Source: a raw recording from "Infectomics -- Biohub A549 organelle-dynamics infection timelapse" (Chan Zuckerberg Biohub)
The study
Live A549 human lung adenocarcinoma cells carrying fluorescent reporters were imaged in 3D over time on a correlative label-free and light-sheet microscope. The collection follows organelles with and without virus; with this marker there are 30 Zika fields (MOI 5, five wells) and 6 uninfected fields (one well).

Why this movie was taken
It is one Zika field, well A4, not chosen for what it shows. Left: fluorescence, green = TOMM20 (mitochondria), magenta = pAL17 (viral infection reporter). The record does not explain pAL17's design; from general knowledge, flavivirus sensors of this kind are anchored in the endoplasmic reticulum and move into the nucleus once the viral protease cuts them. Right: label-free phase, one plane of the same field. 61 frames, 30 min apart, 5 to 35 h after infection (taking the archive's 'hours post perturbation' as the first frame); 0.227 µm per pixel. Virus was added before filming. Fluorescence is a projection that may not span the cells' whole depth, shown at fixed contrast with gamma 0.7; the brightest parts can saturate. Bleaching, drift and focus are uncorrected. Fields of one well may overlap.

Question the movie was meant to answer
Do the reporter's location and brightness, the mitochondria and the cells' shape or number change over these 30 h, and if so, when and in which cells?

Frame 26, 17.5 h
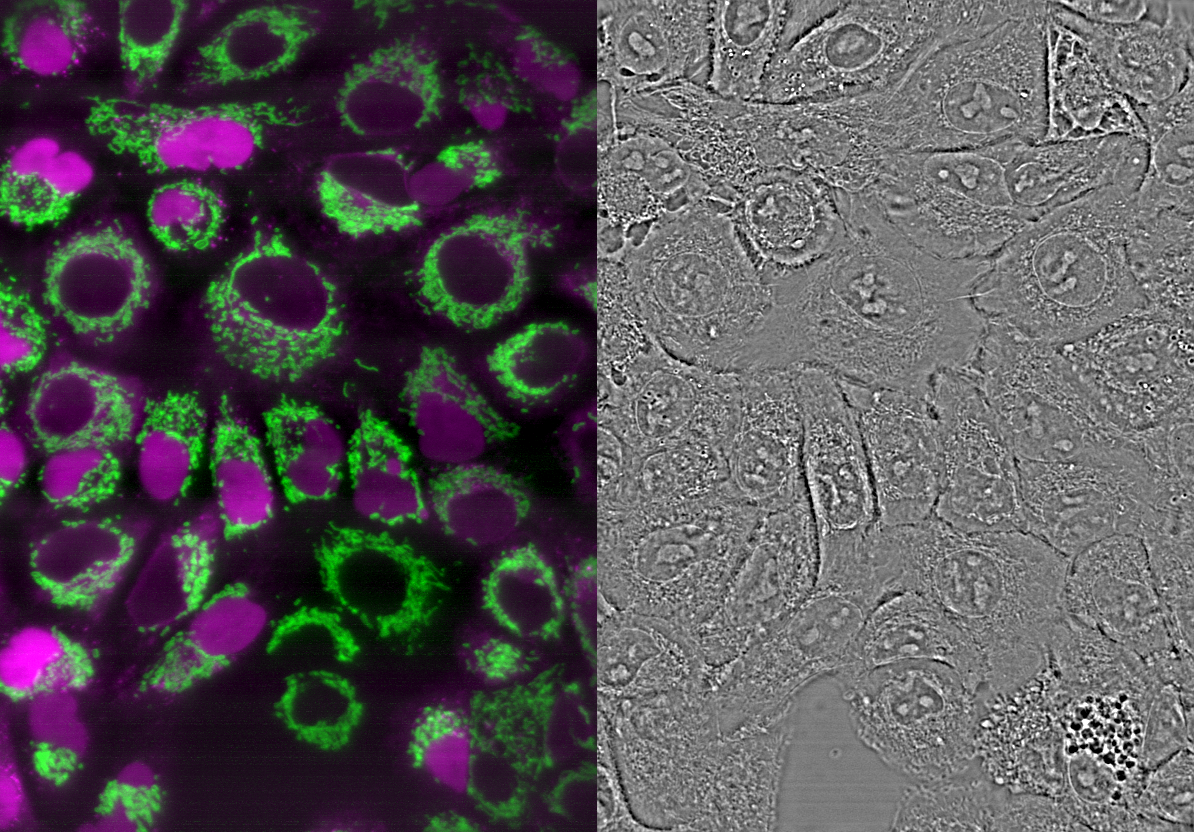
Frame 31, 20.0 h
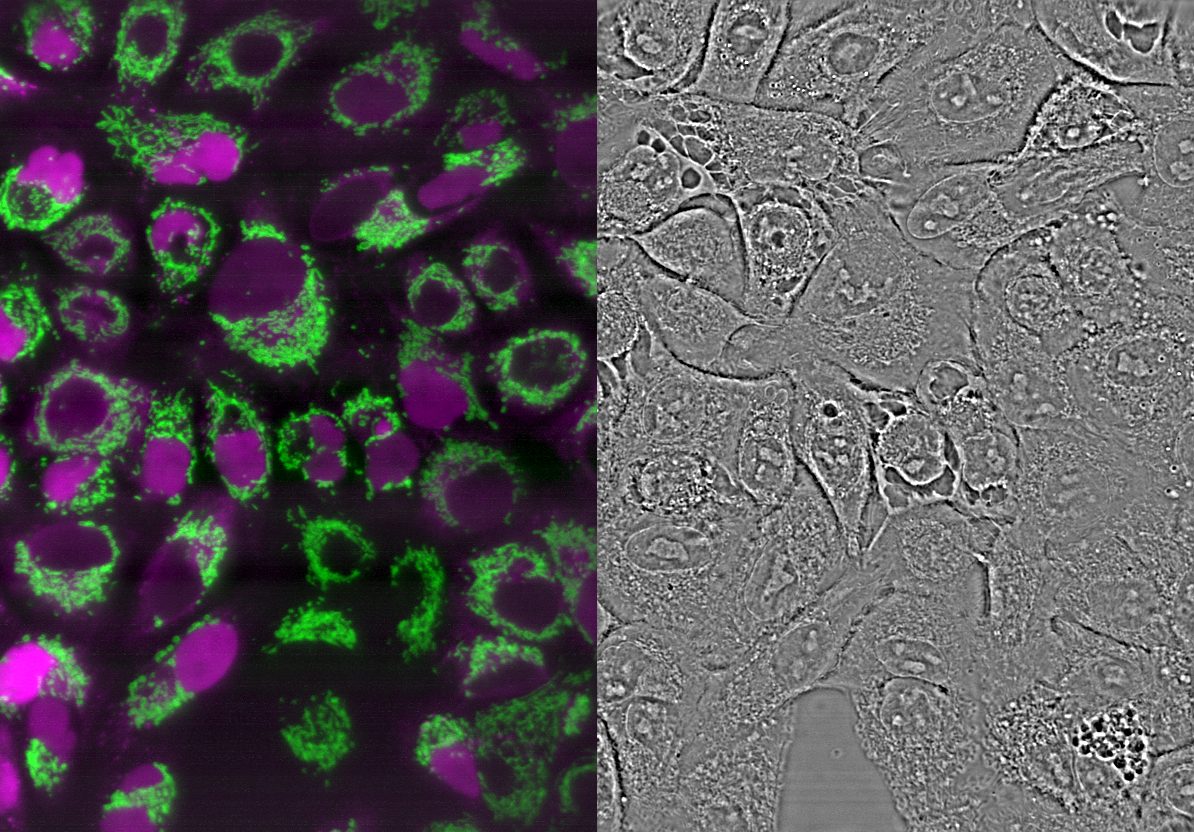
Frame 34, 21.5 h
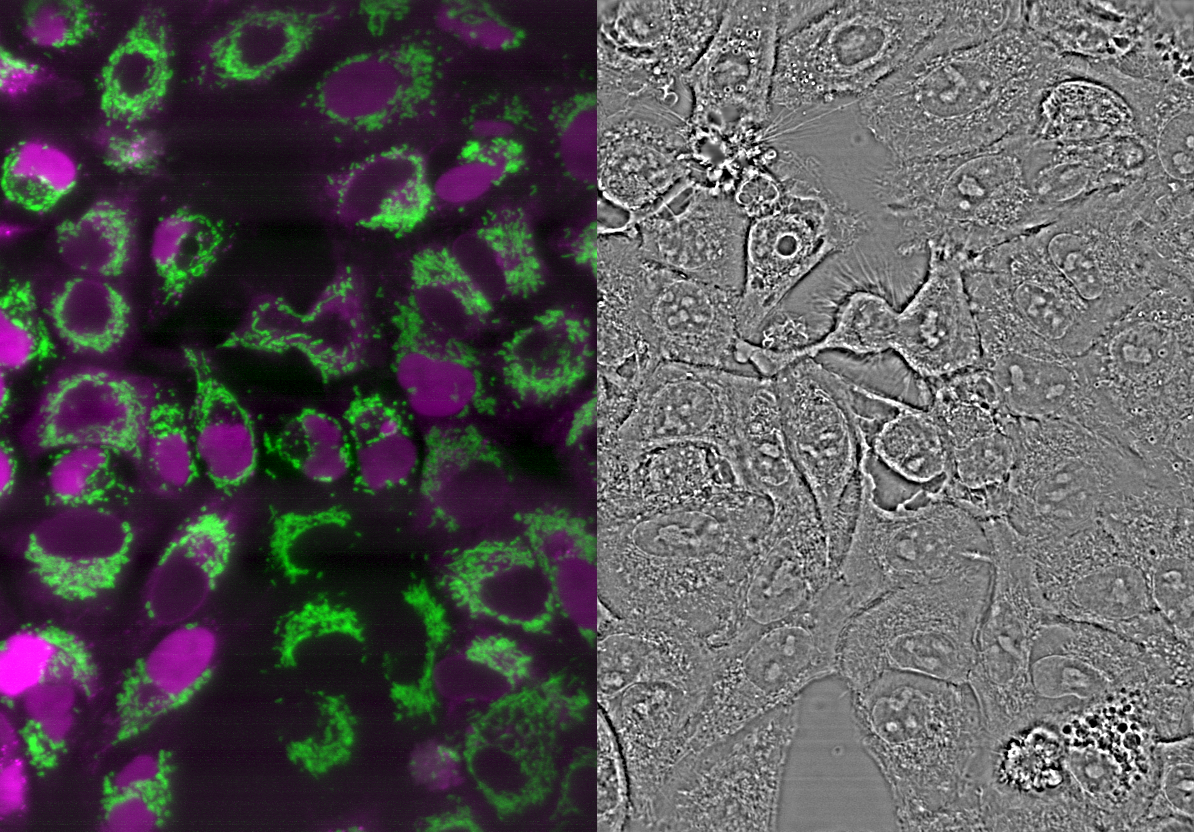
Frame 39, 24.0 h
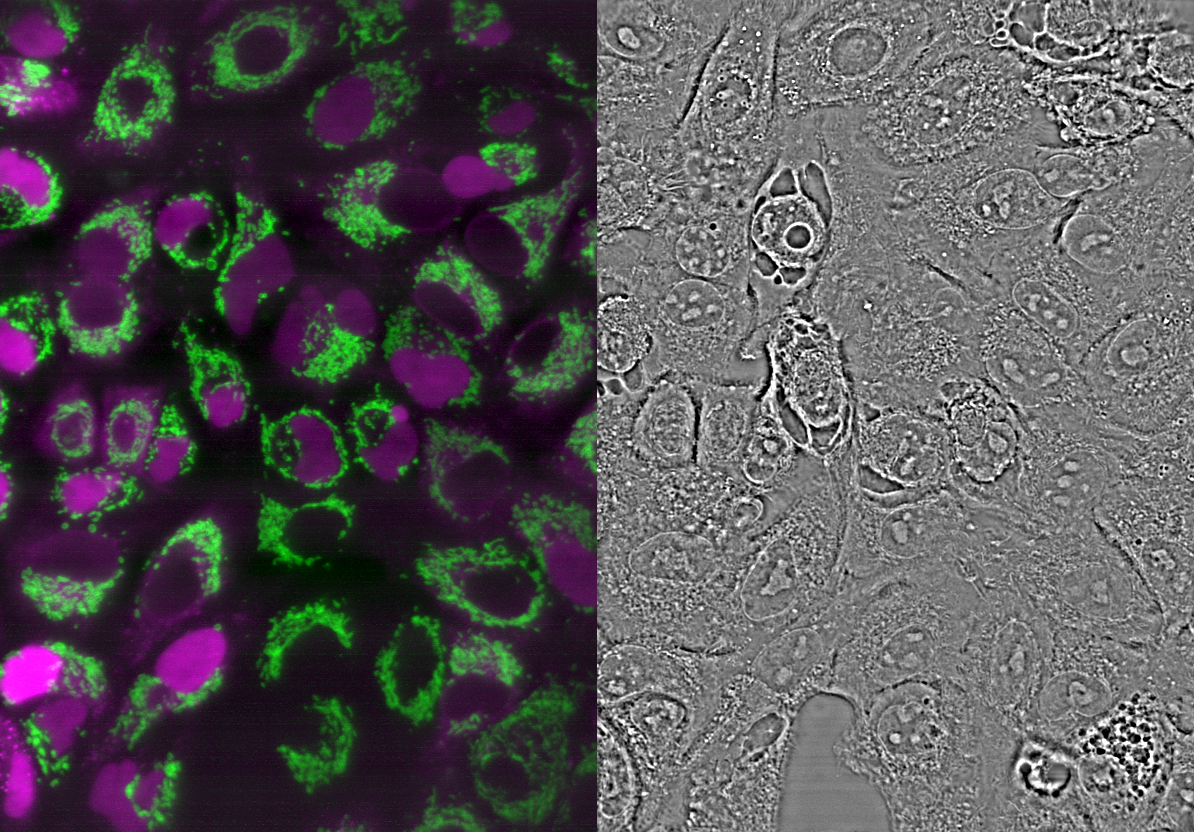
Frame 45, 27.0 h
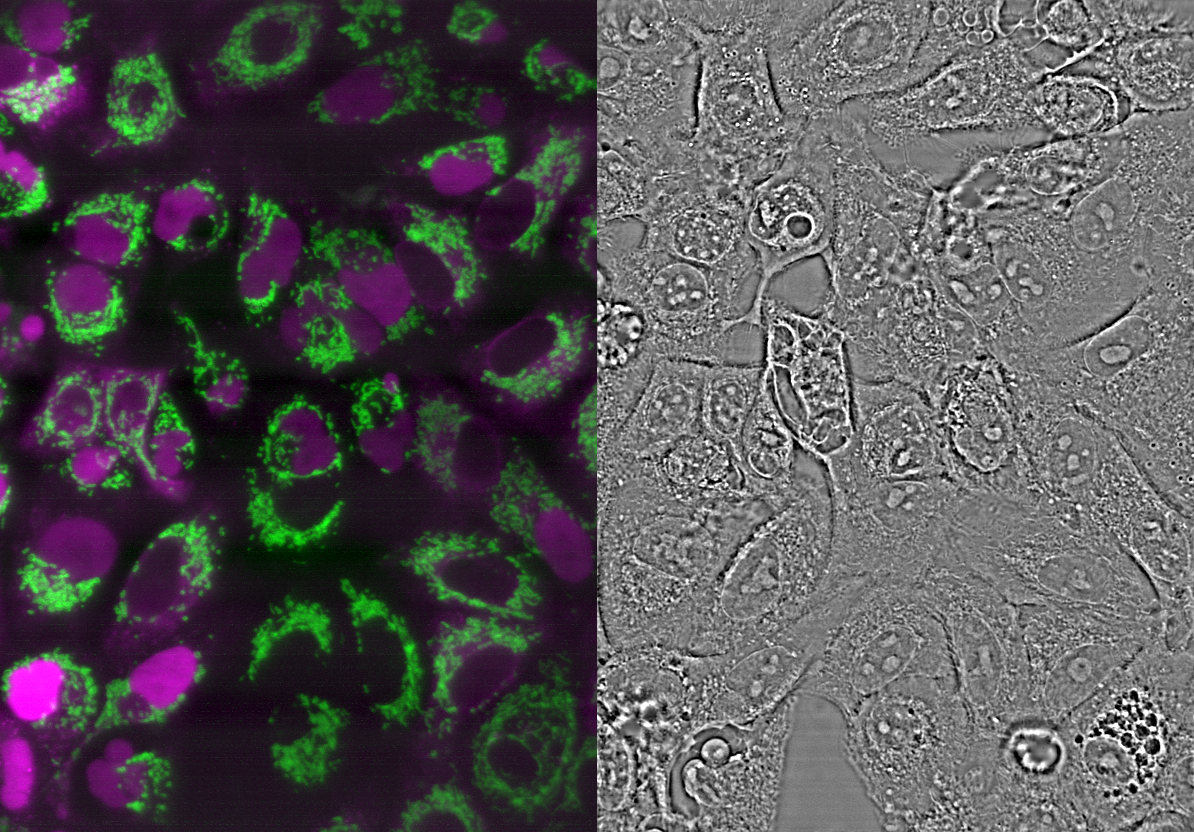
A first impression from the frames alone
The same juxtanuclear round zone, rimmed by mitochondria, dents the nucleus in four reporter-positive cells. Seen: in all four cells the pAL17-marked nucleus becomes a crescent, a kidney or deep lobes facing a round, pAL17-poor zone. TOMM20 rims this zone and in places lies across it. It is present by about 17-18.5 h and lasts many hours. In the compact cell it becomes a round dark void at the site of the bullseye-like inclusion seen in phase. Known: flaviviruses gather ER into perinuclear replication compartments that can displace other organelles. Inference: the zone may be a replication compartment or swollen ER pressing on the nucleus, rather than general contraction. A giant endosome, a centrosome-centred mitochondrial mass or an engulfed neighbour would look similar.

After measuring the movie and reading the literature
Zika's round factory zone dents the cell nucleus
In 10 of 66 sampled views from four Zika-infected fields, and in none of 33 from two uninfected fields, a round area ringed by mitochondria sits in a dent of the nucleus, which resembles the bean-shaped nuclei already described beside Zika's replication compartment, although no viral or membrane marker was available to prove that this is what it is.

Not tested first: no ER, viral, lysosomal or centrosome marker and no z-stack was available, so what the zone is made of, and whether it pushes on the nucleus, is inferred.

Zika virus rebuilds the endoplasmic reticulum into a compartment beside the nucleus. The first reader saw, in four reporter-positive cells, a round zone rimmed by mitochondria against a dented nucleus. By eye the zone and the concave nucleus are there in 4 of 4. In the left-edge cell, mitochondria fill the space until about 15 h and by 16.5 h ring a round area cupped by the nucleus. The two sisters follow by about 17-20 h and keep it for around ten hours.

It is not one structure. Three zones are textured in phase with mitochondria in or over them. The compact cell instead develops a smooth phase-dark disc growing from about 3 to 6 um and empty in both channels: a fluid vacuole of unknown origin.

The dent is less tidy than the zone. Only the left sister shows a clean onset (solidity 0.94, then 0.82-0.87). The right sister fluctuates, and the left-edge and compact nuclei were already concave at 12 h or earlier. Nuclei also halve in area, so contraction contributes. Projection could overlay mitochondria on the zone, but the single-plane phase images show matching discs.

In shuffled crops at 22.5 h I scored 10 of 66 Zika crops clear (9 textured, 1 vacuole), in all four Zika fields, and 0 of 33 uninfected. Scoring was partly blind, sensitivity is unknown, and both control fields come from one well. Uninfected cells do have concave nuclei, but beside filled mitochondrial masses. An automatic shape measure gave lower solidity in controls; it was missegmented and unusable.

The record has no paper. The nearest paper opened reports that Zika forms a toroidal viroplasm beside the nucleus, mature in 79% of infected cells at 24 h, with the nucleus typically bent into a concave bean-like shape (PMC8699624). Others place it around the centrosome (PMC13517270) and show one-sided replication vesicles in a vimentin cage in A549 cells, with mitochondria condensing there in West Nile infection (PMC13288479).

I favour the replication compartment for the three textured zones (about 0.75); an aggresome-like centrosomal mass is the main rival and may be the same object. The main finding is therefore already known. What remains is the live mitochondrial rearrangement and one cell with a vacuole at the site. Raw z-stacks with ER, dsRNA, NS3, LAMP1 and centrosome staining would decide.

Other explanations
1) Aggresome or centrosomal mass in a vimentin cage: reported for WNV and ZIKV in A549; overlaps with the favoured answer; about 0.12 as a distinct thing. 2) General contraction folding the nucleus: nuclear areas halve over the same hours and 3 of 4 cells lack a clean dent onset, so it may account for part of the denting; it does not by itself explain a round rimmed zone lasting about 10 h; about 0.08 alone. 3) Engulfed neighbour: no second nucleus or outline within the textured zones in phase, and the left-edge zone emerges inside the cell's own mitochondrial mass; about 0.03. 4) Giant endosome or swollen ER: fits the compact cell only. 5) Ordinary perinuclear mitochondrial mass: uninfected cells also have concave or lobed nuclei, so concavity alone is not virus-specific, but their masses are filled, not rimmed (0/33 scored); about 0.02.

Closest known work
Nearest: PMC8699624 (opened, passages). Zika in SNB19 astrocytoma cells makes a compact toroidal viroplasm beside the nucleus (79% of infected cells at 24 h, 23% at 12 h) and 'the nucleus is typically distorted into a concave bean-like shape adjacent to the viroplasm' (Figure 1a-e,h and Movie S1 per text; not viewed). Same: zone, dent, timing. Different: identified with ER and viral markers, other cell line; the word search for 'mitochond' hit only a reference title. Left as new: live mitochondrial rearrangement around the zone in A549, and one cell with a vacuole. PMC13517270 (opened, passages): compartment around the centrosome; NS3 alone gives a similar body; only MR766 gave consistent toroids; no mention of mitochondria. PMC13288479 (opened, passages): A549; WNV and ZIKV replication vesicles on one side of the nucleus by 30 h in a vimentin cage; WNV mitochondria condensed and colocalised there. PMC10754076 (opened by search words; abstract): live ER converging into a perinuclear main compartment. PMC8435300 and PMC6971992 (abstracts only). Searches on vacuoles gave no paper on a single large juxtanuclear vacuole in Zika cells; only open-access titles and abstracts were searched.

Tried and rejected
Automatic nuclear segmentation and solidity across all movies: invalid, because in uninfected cells the reporter stays cytoplasmic and outlines follow cell bodies. Taken at face value it goes against the reading: solidity was lower in controls (about 0.71-0.85) than in Zika fields (about 0.76-0.92). Automated tracking lost the compact cell after frame 33 and never followed the comparison neighbour, so there is no measured control cell for the dent. 'One structure in all four cells' rejected: 1 of 4 is a vacuole. P values as proof of a well-level effect rejected: one control well.

